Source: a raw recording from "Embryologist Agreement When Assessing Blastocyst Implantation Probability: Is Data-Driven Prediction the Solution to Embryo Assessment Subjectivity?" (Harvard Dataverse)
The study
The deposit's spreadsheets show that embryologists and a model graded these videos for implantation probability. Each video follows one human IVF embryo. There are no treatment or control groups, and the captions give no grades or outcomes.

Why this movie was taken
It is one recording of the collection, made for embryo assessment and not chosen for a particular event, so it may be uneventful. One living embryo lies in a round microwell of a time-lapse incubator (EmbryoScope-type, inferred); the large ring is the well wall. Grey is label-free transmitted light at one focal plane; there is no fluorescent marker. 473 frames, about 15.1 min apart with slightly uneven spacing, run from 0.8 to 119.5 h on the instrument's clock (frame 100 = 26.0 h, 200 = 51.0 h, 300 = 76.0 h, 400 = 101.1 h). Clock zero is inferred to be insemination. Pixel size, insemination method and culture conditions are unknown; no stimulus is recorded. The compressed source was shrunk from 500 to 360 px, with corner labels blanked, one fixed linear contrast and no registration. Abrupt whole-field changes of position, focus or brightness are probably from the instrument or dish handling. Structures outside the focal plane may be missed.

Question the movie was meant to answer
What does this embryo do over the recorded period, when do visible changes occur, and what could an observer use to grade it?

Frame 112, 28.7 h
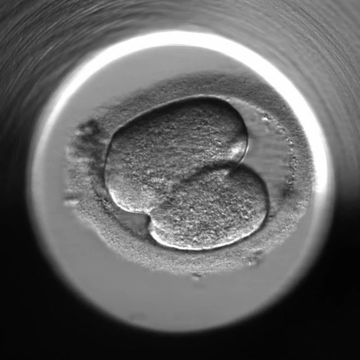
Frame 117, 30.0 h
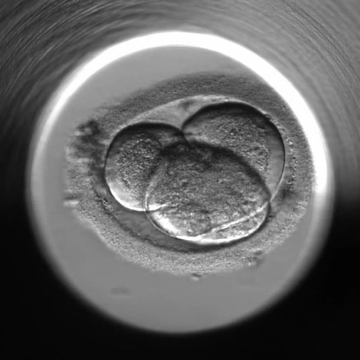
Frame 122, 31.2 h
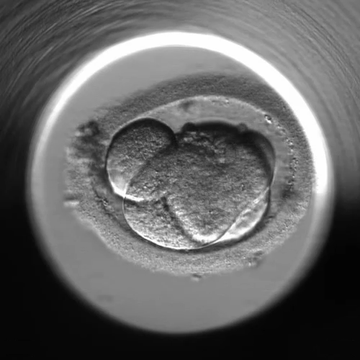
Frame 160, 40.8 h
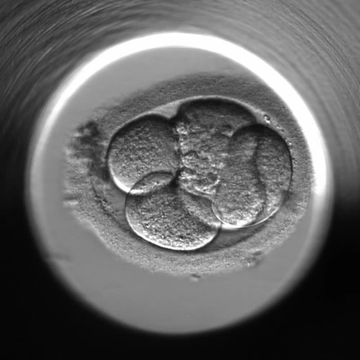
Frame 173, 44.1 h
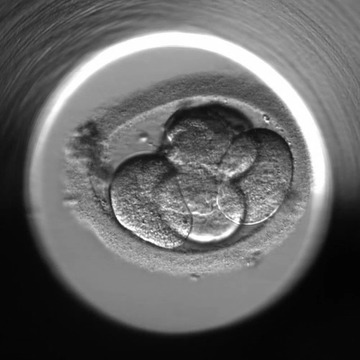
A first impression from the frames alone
Crumpled seam precedes the fragmentation burst by many hours. Seen: right after the three-way cleavage a rough, beaded edge with small bumps lies at the cell junction (31.2 h). It brightens and widens while the large cells are otherwise quiet (34.5 and 38.0 h), becomes a ruffled band across the central cells at 40.8 to 41.3 h, and the same region is a cluster of unequal bodies at 48.1 h. Known: direct cleavage is linked to chromosome missegregation and fragmentation. Inference: the abnormal first mitosis may leave one unstable cortical site, such as an incomplete or extra furrow, that keeps blebbing through interphase and seeds the later fragmentation. The notes treat the early bumps and the later fragments mostly as separate episodes. Overlap with other cell edges could make unrelated structures look continuous.

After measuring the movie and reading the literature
Early debris does not visibly seed later fragments
In this one human embryo, small blebs left by an abnormal first division sat almost unmoved between the cells for hours, and the main burst of fragments came later, during or after the division of a neighbouring cell that had looked smooth, so the early blebs are not shown to have caused it.

What could not be tested comes first. Whether seam material enters the later fragments cannot be decided: patch identity is lost at frames 158-163, cells overlap, and there is one focal plane every 15 min. Whether direct cleavage makes such a seam predictive cannot be tested, because 0 of 3 other movies opened shows it. The edge test meant to confirm ruffling of cell L away from the seam did not confirm it. Everything below concerns one embryo.

The first cleavage is abnormal: a furrow at 111-112 and a second at 115-116 that cuts off a smaller upper-left cell, L. Beads appear in the first furrow at about 29 h, and from 31.2 to 40.3 h a beaded seam with bumps lies where the cells meet. It is real: texture 14-19 against about 10 in L, with constant background.

It does not bleb continually. At frames 128-145 (about 33-37 h) it changes less between frames (3.2-3.6) than smooth cytoplasm (5.0-6.7); the same measurement gives 13-14 around the divisions, so it can detect activity. Patch matching agrees, 0.90 against 0.53 and 0.29. Against a fully inert seam, its change rises to 7-8.5 from about 37 h as cells shift, before visible division.

At 40.5-41 h the two larger cells divide and the rough material opens into a band, then contracts. L's traced outer edge stays smooth to 166 (0.12-0.27 px). It then becomes cornered, by eye ruffles, and splits into lobes at 42.3-43.8 h. Fragments bud at 45.8-48.1 h. They come probably from L, possibly also from the top cell. L bordered the seam, and at 166-167 the rough patch looks continuous with one of its lobes, so the first reader's refutation test is not met outright; the seeding claim is unsupported rather than disproved.

All 3 other movies leave debris at a two-cell first division, so debris is not specific to three-way cleavage. In LIDI_1272 a smooth cell fragments opposite the earlier debris; in HKHG_427 the beaded side stays beaded, which is compatible with a lasting site.

Overlap within the single plane could produce part of the band at 159-166 and the apparent continuity with L. It does not explain bumps standing in the perivitelline space. No averaging was involved; compression and shrinking could blur fine blebbing and 15 min sampling could miss fast cycles.

I favour two division-linked shedding episodes. A shared mitotic defect is untested. PMC11092204 already describes early blebs and separate fragmentation episodes within one embryo; only this example's timing is added. The source paper was not readable.

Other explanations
1. One unstable cortical site persists and seeds the burst (first reader), about 12%. For: same broad upper region, L touches the seam, HKHG_427 compatible. Against: quiet seam at 128-145; identity lost at 158-163; LIDI_1272.
2. Seam fragments fuse with L or are swept over it and disturb its division, about 13%. For: continuous-looking lobe at 166-167; resorption is known. Against: no fusion resolved, and overlap would look the same.
3. Seam and band are mainly overlap or projection of edges, about 5%. Against: bumps project into the perivitelline space at 122-146. For: part of the 159-166 band may be overlap.
4. Other, about 5%. The top cell T, not L, may supply the smooth dome at 174-179 and many fragments; this changes the cell assignment but can hold under any of the above.

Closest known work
Nearest: PMC11092204 (opened, passages), a review reporting fragments as dynamic 'bleb-elaborations', definitive and pseudo-fragmentation at different stages of one embryo with possibly different causes, fragments moving around blastomeres, and mitotic errors linked to fragmentation at interphase or after first cytokinesis. Same: early debris and later fragments as separate episodes. Differs: no tracking of one seam after direct cleavage. Left as new: only this single example with its timing.
PMC8836137 (opened, passages): persistence and resorption of early fragments; abnormal cytokinesis. Same kind, no such case.
PMC10875028 (opened, passages): fragmentation during or after multipolar division, with DNA data that are absent here.
PMC5132229 (opened, passages): direct unequal cleavage, 21,261 embryos, 9.8% at first cleavage. The passages read do not track fragment sites.
PMC6396419: tried, not in the open collection.

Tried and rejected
First edge trace of L jumped to the zona from 168 and sat slightly outside the cell, so its apparent rise to 0.50 px is discarded. Second trace followed the cell to 166 but failed to register the ruffling seen by eye at 169-170. Whole-embryo rough-texture fraction was dominated by bright cell edges. Seam ROI after 158 was dropped because cells move through it; decorrelation there is not proof of resorption. Drift and gain were rejected (background 9.8, shifts at most 2.1 px). MWRQ_1163 was not scored for fragment site: debris, and large activity spikes at 158-172 with movement of the whole embryo. Lineage tracking through 166-180 is unreliable in one plane. Last literature search refused.

